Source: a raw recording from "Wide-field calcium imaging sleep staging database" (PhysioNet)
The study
A collection of widefield GCaMP recordings from 12 mice, made at 16.81 Hz and scored by the authors in 10 s epochs as wake, NREM sleep, REM sleep or artefact, as a sleep-staging resource.

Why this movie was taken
It is one minute of one recording of mouse Ms12, one of many in the collection. The excerpt was chosen to include a change of state if there was one, not for what it shows, so it may be uneventful. All six 10 s epochs were scored awake. The view is the whole dorsal cortex; the front of the brain appears to be up. GCaMP reports calcium; single cells are not resolved. Mid-grey is baseline, white +2.4%, black -2.4%; outside the brain is black. Contrast is fixed for this movie but differs between movies. The data are as processed by the authors: the whole-brain mean appears to have been removed, so shared slow waves are hidden and regions can look opposed. There are 504 frames from 0 to 60 s (about 0.12 s apart), each the mean of 2, enlarged 4-fold. Scale not recorded. No stimulus is mentioned; the exact GCaMP line is not given.

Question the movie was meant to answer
How does relative calcium signal vary over the dorsal cortex during this minute, where, how fast, and how alike are the two sides?

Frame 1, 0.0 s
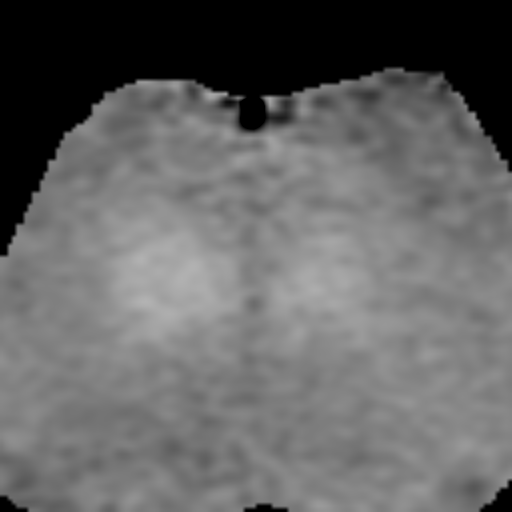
The mouse's two cortical hemispheres lie on either side of the midline, with frontal and motor cortex toward the front, somatosensory cortex in the middle, and retrosplenial and visual cortex behind. When neurons fire, calcium enters and GCaMP fluoresces more, so each point pools the activity of many cell bodies, dendrites and axons, weighted toward the upper layers. In other work, callosal fibres and shared thalamic and neuromodulatory input keep matching areas of the two sides in step, and wakefulness breaks cortex into regional, movement- and sensation-linked patterns. This minute, scored awake with no stimulus mentioned, tests how such spontaneous activity varies and how closely the hemispheres match.

At this moment the cortex is near baseline with a weak, bilateral regional bias: a broad central patch in each hemisphere, probably medial sensorimotor cortex, sits slightly above the brain average, somewhat more strongly on the viewer's left, while posterior and frontolateral cortex sit near or just below it. Because the shared signal appears to have been removed, this shows relative activity, not silence elsewhere. The extreme, sharp-edged dark spot at the frontal midline is too abrupt for pooled neuronal calcium, and is more likely a vessel, window-edge or masking effect. One frame cannot show whether the central patches are rising or fading.

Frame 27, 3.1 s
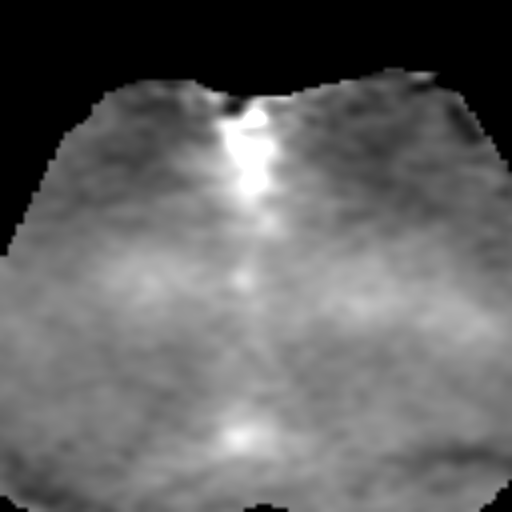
The cortex moves from a diffuse, near-baseline pattern into a stronger one shared by both hemispheres. The central patches soften over the first two seconds as relative activity shifts forward. Between 2.6 and 3.1 s frontolateral, probably motor, cortex drops on both sides, while a band through probable somatosensory cortex rises, about 0.2 s earlier on the viewer's right, where it also reaches further laterally. Such speed and bilateral matching suit a switch in shared cortical drive, perhaps with a movement or arousal change, though behaviour is not shown. With the mean removed, the frontal fall may only mean that these areas rose less than the rest.

The midline rises most, saturating at the front with a separate posterior patch. Medial frontal and retrosplenial neurons may contribute, but the narrow shape follows the superior sagittal sinus, so blood-volume change or brain motion probably adds much of it. The spot at the frontal edge flips between dark and bright even while cortex is quiet, which rules out a fixed mask but makes it a poor marker of any particular event.

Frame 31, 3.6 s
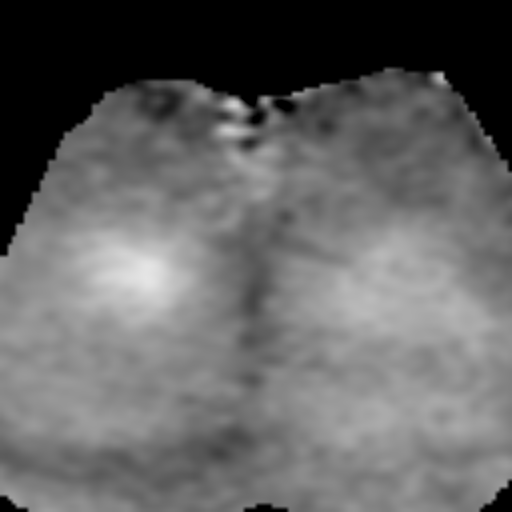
Activity in the somatosensory band becomes lopsided. On the viewer's left, probable limb somatosensory cortex builds over about half a second into a compact, rounded focus, while its partner stays broader and weaker, fading somewhat by 3.5 s before spreading again at 3.6 s. The focus keeps its place as it grows, as expected if one local population is being recruited rather than a wave passing through. Both sides still rise together, so shared drive probably persists, with extra one-sided input, perhaps from a limb movement or touch, though no behaviour is shown. Frontolateral cortex climbs back toward baseline on both sides, partly perhaps because the removed mean has shifted.

The midline reverses: its posterior patch peaks near 3.2 s, then turns dark between 3.5 and 3.6 s, along with a strip following the sinus. GCaMP usually decays more slowly, and so do blood-volume responses, so I would now favour brain or vessel motion over the slow blood-volume change suggested earlier.

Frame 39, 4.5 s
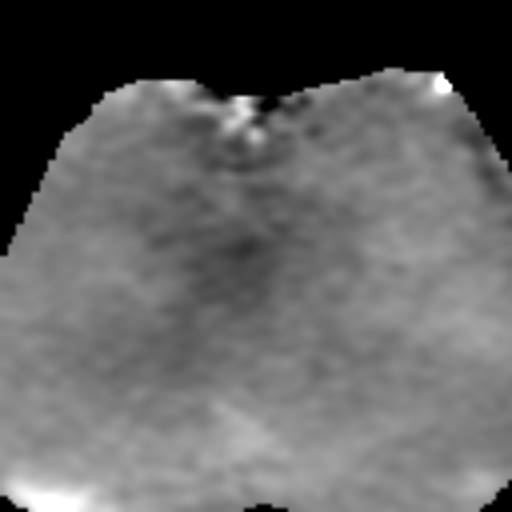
The somatosensory burst ends in steps, and the two sides become more alike as it does. The focus on the viewer's left loses about a third by 3.7 s, slipping slightly outward, then both sides recover a little together near 3.9 s, when the partner has tightened into a comparable patch. Both then collapse by 4.3 to 4.5 s, leaving a faint lateral remnant. The shared rebound suggests that a second, weaker volley of common drive reached both hemispheres before firing stopped, with calcium clearance and GCaMP's off-rate setting part of the slope.

Central medial cortex now falls below the brain average: the dark strip along the sinus broadens by 4.4 to 4.5 s into both hemispheres, further on the viewer's left. That spread weakens a purely sinus-motion reading; lower medial neuronal activity may contribute, as might delayed blood-volume absorption, depending on the correction used. Medial frontal cortex instead brightens and darkens several times between 3.7 and 4.5 s, too fast for blood volume and probably partly motion.

At the posterior edge on the viewer's left, signal saturates between 4.2 and 4.4 s, with only slight brightening opposite. Visual cortex could contribute, but its abruptness beside the window margin favours motion or a vessel.

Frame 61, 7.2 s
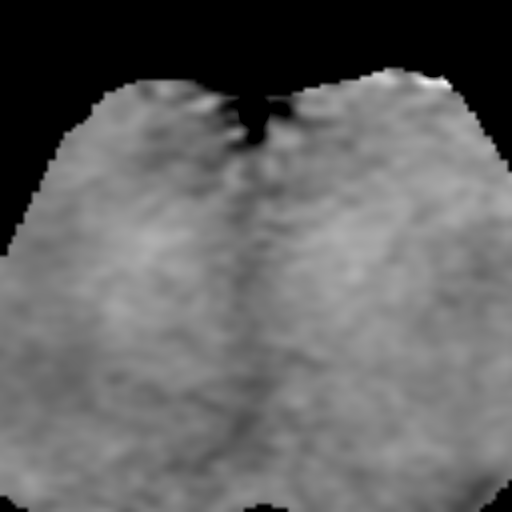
After the burst, cortex settles and then forms a second paired central pattern. The medial dip spreads into both hemispheres by 5.0 s and is nearly gone by 5.4 s. Its spread across cortex supports a real relative drop in medial sensorimotor activity, though a delayed blood-volume contribution remains possible. The glow at the posterior edge on the viewer's left takes about 2.5 s to fade, longer than a single jolt of motion would leave it.

From about 6.2 s, the central sensorimotor territory on the viewer's left rises above the brain average. Its partner is faint until 6.7 s, then overtakes it at 6.9 s, when both peak as matching patches near 0.7 to 0.8%; both are already weakening by 7.2 s. Callosal conduction takes only tens of milliseconds in other work, so an onset lag of roughly 0.4 s probably reflects uneven input or local excitability rather than simple relay between hemispheres, whereas the joint peak suggests that a shared volley then reached both sides. Posterolateral cortex on the viewer's left stays slightly low.

The dark strip along the sinus returns during this paired rise.

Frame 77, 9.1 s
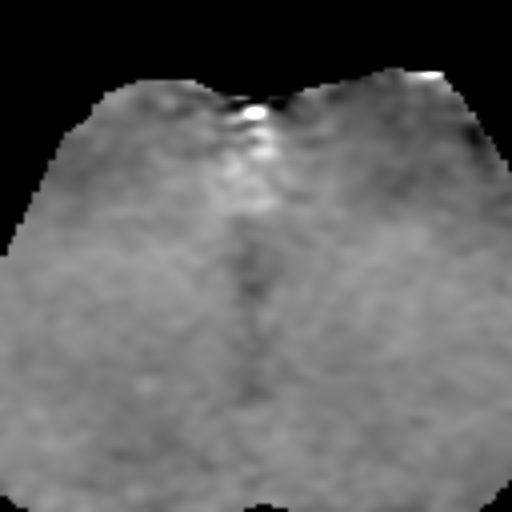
The cortex swings from frontolateral to somatosensory dominance, a weaker version of the pattern seen near 3 s. Lateral, probably whisker or face, cortex on the viewer's right flares at 7.4 and again at 8.0 s without a matching partner. Between 7.6 and 8.0 s frontolateral, probably motor, cortex rises, about twice as strongly on the viewer's right, then falls within half a second to about 0.5% below average on both sides alike. Probable somatosensory patches brighten from 8.2 s, stronger on the viewer's right, and by 8.9 s stand at equal height in both hemispheres before weakening; the frontal drop persists at 9.1 s. The early lead has switched sides since 3.6 s, so the earlier imbalance was not fixed; shared drive probably recurs with variable one-sided input. Mean removal still leaves open whether frontolateral firing truly fell.

Medial frontal cortex rises from about 8.5 s and spreads a little to both sides of the midline, while the strip behind it stays dark. One uniform sinus signal cannot explain these opposite changes, so medial motor or cingulate neurons may contribute.

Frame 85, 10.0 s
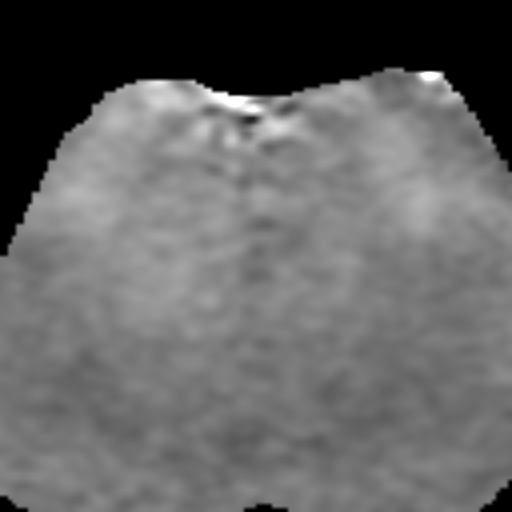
The cortex reverses its front-to-back balance within about a second. Frontolateral, probably motor, cortex is still low on both sides at 9.2 s, returns close to baseline by about 9.5 s, and stands about 0.6% above it in both hemispheres by 10.0 s, while posterior cortex slips below average. This bilateral timing again suggests shared drive, now perhaps favouring motor areas. With the mean removed, though, the posterior decline may partly be the counterpart of the frontal rise.

Local differences ride on this swing. A lateral patch, perhaps face or whisker cortex, flashes on the viewer's right at 9.3 s, and another, further forward, follows at 9.5 to 9.7 s; a comparable area opposite is clear only by 10.0 s. Sensorimotor cortex on the viewer's left forms a compact focus that peaks at 9.8 s, in the same place as the 3.6 s focus, with almost no partner, and halves within about 0.25 s. One population recruited twice on one side suggests a local input, perhaps a movement or touch of the opposite limb, though no behaviour is shown.

The medial frontal rise fades as frontolateral cortex recovers, which fits a shared cortical pattern.

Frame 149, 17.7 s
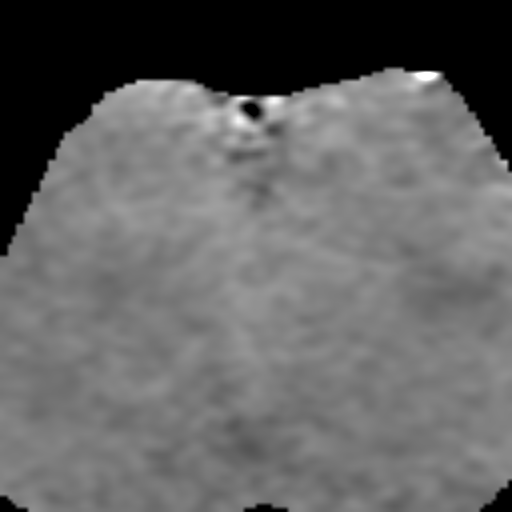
The cortex enters a stretch of mostly weak regional biases, broken by one strong lateral event. The frontolateral rise has gone by 11.3 s. At 11.6 s lateral cortex on the viewer's right, probably whisker or face somatosensory cortex, rises to about 1.2% while its mirror point stays at baseline, and frontolateral, probably motor, cortex falls on both sides. So local and brief an event suits one-sided sensory or movement input rather than shared drive, though no behaviour is shown.

At 12.5 s frontolateral cortex is low mainly on the viewer's right, while around 13.6 to 14.0 s soft central sensorimotor patches stand above average at matching positions on both sides, first stronger on the viewer's right, much like the opening pattern. Medial frontal cortex is relatively high at 15.1 s, and by 17.7 s most of cortex is close to the brain average, with shallow lateral dips on both sides, clearer on the viewer's right. The return of the paired central patches suggests that cortex revisits a few preferred patterns, probably set by shared input and callosal wiring. Near-uniform signal means that regions differ little, not that neurons are silent: a rise common to all areas would have been removed.

A small posterior midline dip recurs in the same place, perhaps reflecting retrosplenial activity or venous blood.

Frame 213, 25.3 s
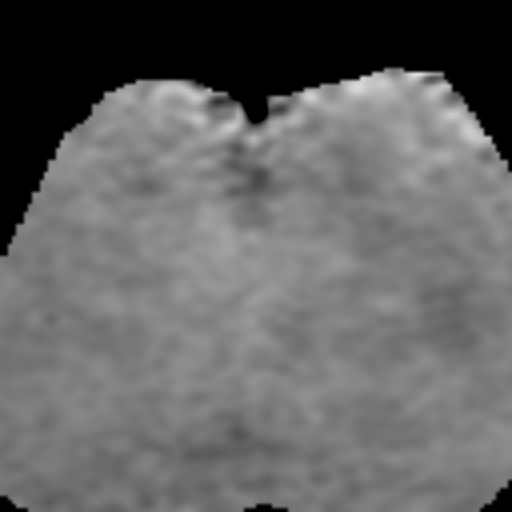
The cortex re-forms the pattern seen near 3 and 8.5 s, then passes into a long midline low. After a brief paired frontolateral rise at 17.9 s, frontolateral, probably motor, cortex is low in both hemispheres by 18.6 s, while central cortex and a lateral band on the viewer's right, probably somatosensory, stand above average. The pattern has gone by 20 s, so this third appearance supports a recurring shared drive with variable lateral bias, although mean removal may exaggerate the opposition.

Between 21.5 and 22.3 s central sensorimotor cortex rises on both sides, by about 0.5%, just as the midline reaches its lowest: the posterior patch bottoms near -1.2% at about 21.8 s. Posterior midline signal then climbs back over some two seconds, while medial frontal cortex stays 0.6 to 1% low to 25.3 s with only short reprieves. At 23.1 s a posterolateral patch, perhaps visual cortex, brightens on the viewer's left with a weaker partner.

Lower retrosplenial and medial frontal activity could contribute to the midline low, but slow venous blood-volume absorption along the sinus is equally plausible; the different recoveries at front and back argue against one uniform cause.

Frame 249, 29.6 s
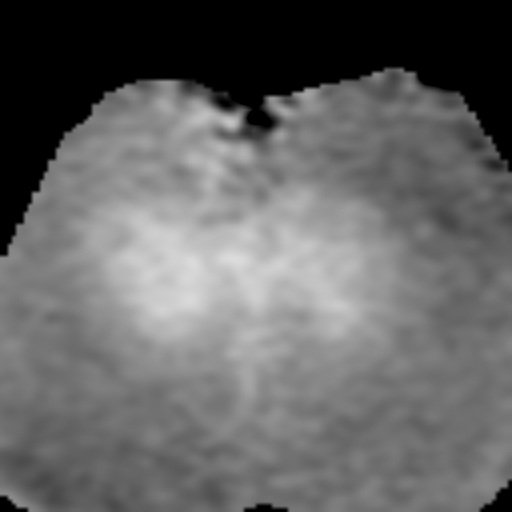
The cortex runs through a fast front-to-back sequence that ends in strong, paired central activation. Frontolateral, probably motor, cortex rises on both sides from 26.0 to 26.5 s, first more on the viewer's right, then falls well below average by 27.2 to 27.8 s. A posterolateral patch, perhaps visual cortex, is high on the viewer's left at 26.7 s. Frontolateral cortex rises again on both sides at 28.7 s; by 28.9 to 29.0 s a lateral, probably whisker or face, patch peaks on the viewer's right alone while central cortex is low, chiefly on the viewer's left.

Between 29.3 and 29.6 s the central territories swing to well above average, joining across the midline and slightly stronger on the viewer's left, as frontolateral cortex falls first on the viewer's right. A strong shared drive probably recruited medial limb sensorimotor cortex, perhaps with movement. A thin bright line along the posterior midline looks vascular, so motion or blood may add there.

The medial frontal low deepens at 26.0 s, eases by 26.7 s, then returns together with a posterior midline dip at 28.6 to 29.3 s. Both are reversing as the central rise begins, so a fast component, neural or mechanical, sits on any slow blood-volume change.

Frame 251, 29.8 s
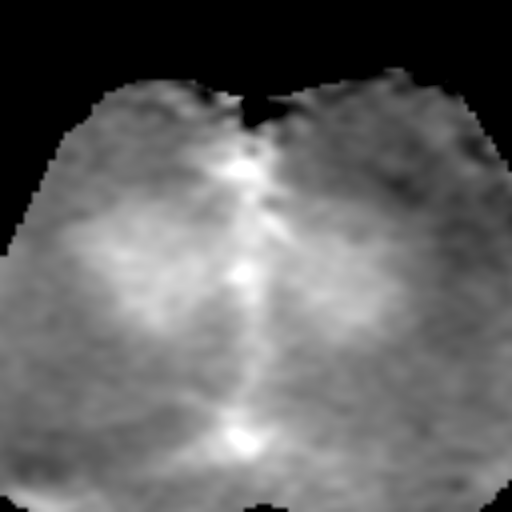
The central activation turns within about a quarter of a second into the pattern seen near 3 s, at greater strength than any earlier repeat. The paired sensorimotor territories peak around 29.7 s, then their brightest part shifts outward and weakens slightly by 29.8 s, while frontolateral, probably motor, cortex drops on both sides, more deeply on the viewer's right. The outward shift probably means that medial limb areas were recruited, and began to fall, about a tenth of a second before neighbouring lateral ones, perhaps as a movement began, though behaviour is not shown.

The midline brightens in beads by 29.7 s and saturates by 29.8 s. Its oblique frontal streak and posterior flare resemble veins joining the superior sagittal sinus. This vessel-like layout and speed favour brain motion or sudden venous displacement over slow neurovascular dilation, although medial neurons may contribute beneath. Blood vessels themselves are another candidate: in other mice, vessels over medial frontal (anterior cingulate) cortex contract at locomotion onset, and less blood lets more fluorescence through without any calcium change (PMC12119086).

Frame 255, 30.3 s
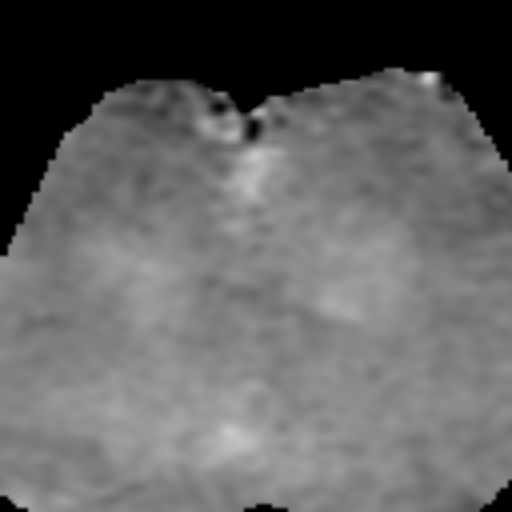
The paired sensorimotor activation winds down while creeping outward. The patches settle into rounded, nearly matched territories by 29.9 s and fade together over about 0.4 s, leaving faint remnants at 30.3 s whose centres lie roughly a fifth further from the midline than at the peak. Medial parts fall first and lateral parts last, on both sides, so the shift begun at 29.8 s continues as brief staggered recruitment or decay rather than a wave crossing cortex. Frontolateral, probably motor, cortex climbs back from its deep low on the viewer's right but sinks a little on the viewer's left, so that both sides reach a similar, moderately low level by 30.3 s. The loss of left-right difference suggests that one-sided input has ended along with the shared drive, with calcium clearance and GCaMP's off-rate shaping the decline.

The flash splits by place. Medial frontal cortex and the central midline ridge lose about two-thirds of their brightness within 0.12 s and the oblique vein-like streak nearly vanishes, faster than neighbouring cortex, which favours transient brain or vessel movement there. The posterior midline patch loses only about a quarter in that step and then fades gradually, so retrosplenial neurons are a better candidate for what remains.

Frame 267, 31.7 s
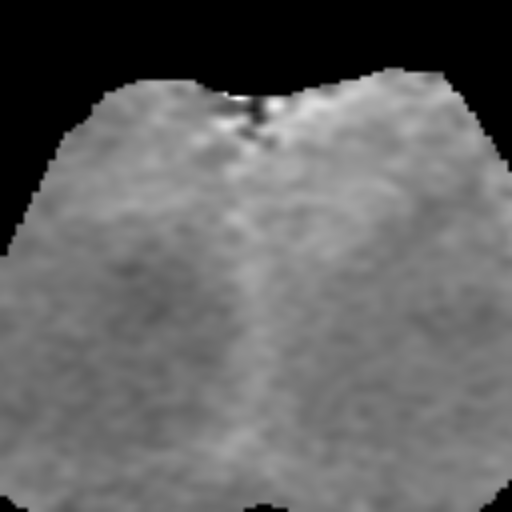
The cortex shifts from the central burst into the reverse balance, with sensorimotor cortex low and frontal and midline cortex relatively high. The paired remnants vanish by 30.5 s and both central areas dip at 30.7 s; the viewer's right then recovers while the viewer's left sinks further, deepest at 31.1 s and still low at 31.7 s. The burst near 3 s also left a dip about 1.4 s after its peak, larger on the viewer's left. Reduced firing after the burst could explain this, but that delay also suits blood-volume absorption if correction is incomplete.

The posterior midline patch brightens again to a second peak near 30.5 s and fades over roughly a second, which favours retrosplenial activity more than the earlier flash did. The medial frontal patch broadens by 30.8 s, and by 31.7 s frontal, probably motor, cortex is mildly raised on both sides, more along the viewer's right front edge. A faint midline strip joins front and back, the opposite of the dark strip after the first burst, so the midline has no fixed after-response.

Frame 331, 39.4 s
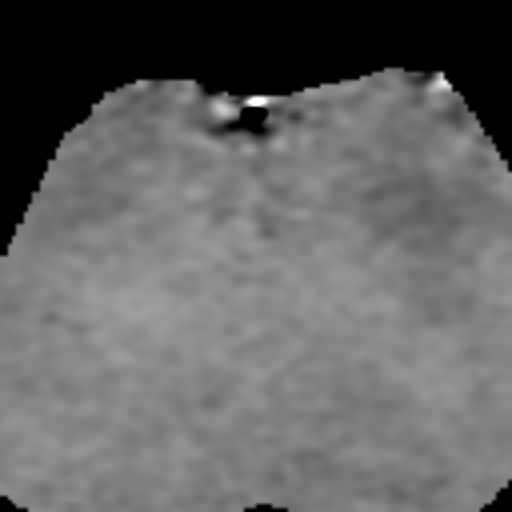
The cortex cycles through brief lateral flares, a frontal swing and a central return, separated by flatter moments. The dip on the viewer's left has largely gone by 33.0 s. Around 33.9 s a compact lateral patch, probably whisker or face somatosensory cortex, reaches about 1% on the viewer's right with medial frontal cortex on the same side; medial frontal, probably secondary motor, cortex then rises on the other side too by 34.2 s, while posterolateral cortex on the viewer's left is low. A weak central dip lingers there at 35.5 s.

The sequence repeats more broadly from 37.5 s: frontolateral cortex drops on both sides, a lateral patch flares on the viewer's right at 37.7 s without an equal partner, a broad central band sinks in both hemispheres by 38.1 s, and frontolateral cortex rises on both sides at 38.3 s. Paired central areas then return at about 0.4% by 39.0 to 39.2 s, with frontolateral cortex low, more so on the viewer's right, and are fading at 39.4 s.

Lateral activity followed within about half a second by frontal activity suggests that sensory or movement input on one side helps engage shared motor drive. The central dip also returns here without a preceding burst, so it need not be an after-effect.

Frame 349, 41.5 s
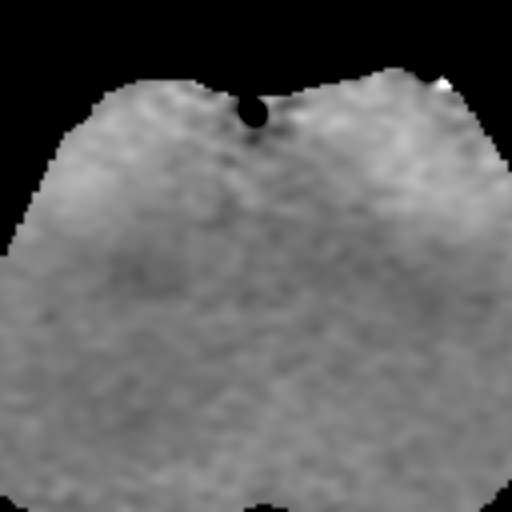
The cortex swings toward frontal dominance, first through a one-sided event and then on both sides. At 40.0 to 40.2 s a lateral patch on the viewer's right, probably whisker or face somatosensory cortex, stands out together with medial frontal cortex, strongest on the same side, while central cortex opposite dips and has no matching patch. In other work whisker motor cortex, a frontal region, is defined by dense innervation from whisker somatosensory cortex (PMC5196025), so this pairing may reflect one-sided whisker input or movement, though behaviour is not shown. The lateral patch is gone by 40.4 s.

Medial frontal, probably motor, cortex is then raised on both sides at 40.4 s, with posterolateral cortex on the viewer's left low. Frontolateral areas join gradually from 40.6 s, then within one step, near 41.4 s, jump to about 0.8% on both sides alike while medial frontal cortex drops back to baseline and central cortex falls. This handover suggests that medial and lateral motor areas can be recruited separately, by different shared inputs, rather than as one frontal block, although mean removal may deepen the central dip.

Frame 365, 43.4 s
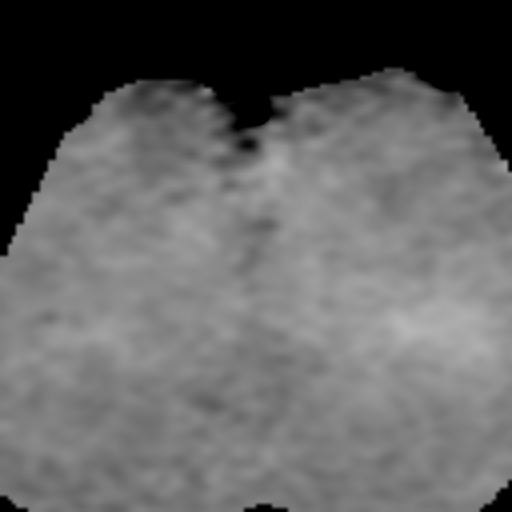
Cortex swings from frontolateral to posterolateral dominance in pulses, with the viewer's right leading. The paired frontolateral, probably motor, rise weakens unevenly, staying higher on the viewer's left at 42.5 s. A lateral patch on the viewer's right, probably whisker somatosensory cortex, brightens three times, at 42.3, 42.8 and 43.2 s, each stronger than the last (about 0.7, 1.0 and 1.6%) and dimming between; the final pulse lies slightly further lateral and forward, so neighbouring populations take part. The opposite hemisphere is low at the first pulse, answers weakly at 42.7 s, and more clearly at 43.1 to 43.2 s with a broader rise reaching further back, perhaps into parietal or visual cortex. Both are fading by 43.4 s.

Pulses about 0.45 s apart suggest repeated volleys, perhaps bouts of whisker input or movement, though no behaviour is shown. In other work whisking weakens callosal coupling between the two barrel cortices (PMC8253780), which would let one side lead. The side difference must be read cautiously, because far-lateral cortex on the viewer's left fluctuates only about half as much as its mirror site in the recordings of this mouse compared, so expression or viewing angle may favour the right. A central dip on the viewer's left at 43.1 s could reflect reduced firing or mean removal.

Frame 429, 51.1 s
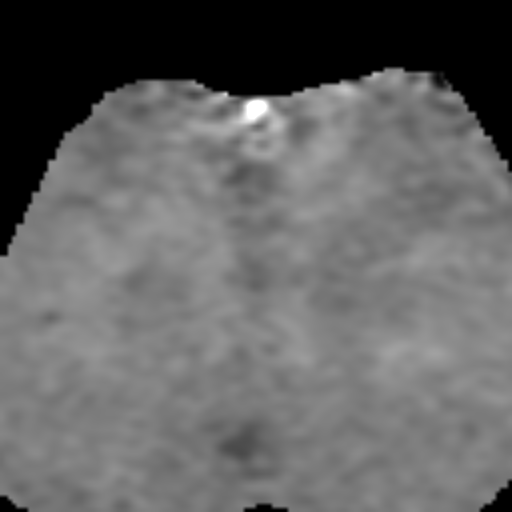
The cortex leaves the lateral episode for a brief midline-weighted pattern, then a frontal one, then weak, shifting biases. Medial frontal and posterior midline cortex, probably secondary motor or cingulate and retrosplenial areas, rise together from 43.6 s, peak near 1.1 to 1.3% at 44.0 to 44.2 s and have weakened sharply by 45 s, while the central territory between them is comparatively low. In other work these midline areas are strongly connected and often co-active, so shared input may have recruited both, although blood along the sinus could link them too.

Between 46.0 and 46.9 s the reverse balance returns: frontal, probably motor, cortex stands up to 0.5% above average in both hemispheres and central cortex is low, without the midline patches, and lateral cortex on the viewer's right joins at its end. Frontal and midline areas can thus rise separately. Paired central cortex is mildly high at 47.5 s, and frontolateral cortex mildly low on both sides at 48.5 s.

Lateral cortex on the viewer's right rises again at 49.3 s as the posterior midline falls by up to 1%; the posterior dip lifts by 50.2 s and returns weakly by 51.1 s, so it is intermittent. Central cortex dips at 50.3 to 50.6 s, deeper on the viewer's right.

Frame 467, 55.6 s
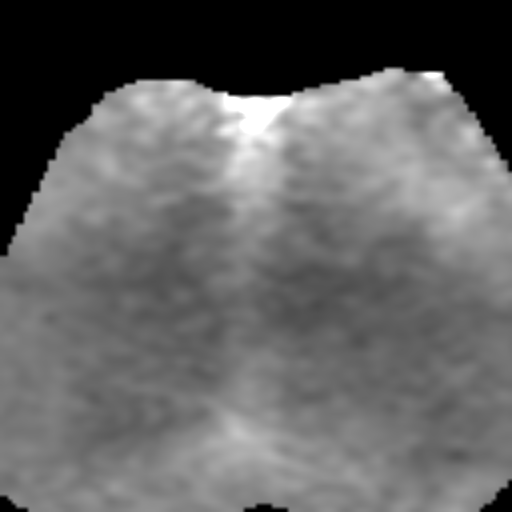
The cortex builds, through two attempts, toward the strongest reverse balance of the minute, with frontal and midline areas high and central sensorimotor cortex low. Small paired central dips at 51.8 s accompany a midline low at front and back. That low lifts between 52.2 and 52.8 s as central cortex rises instead, first on the viewer's left and then on the right. By 53.3 to 53.6 s medial frontal and posterior midline cortex stand about 0.7% above average while the central dip is deep on the viewer's left and half as deep opposite; it spans both sides by 54.0 s, and the contrast has almost gone by 54.3 s.

It then rebuilds from 54.8 s, starting on the viewer's right, and at 55.6 s is strong and broadly bilateral, with frontolateral, probably motor, cortex joining within about a third of a second. Shared drive probably recruits motor, cingulate and retrosplenial areas together, perhaps with arousal or movement. Mean removal would push central cortex down as these areas rise, so it need not have fallen silent. The branching, vein-like lines at the posterior midline suggest that motion or blood adds to the pattern.

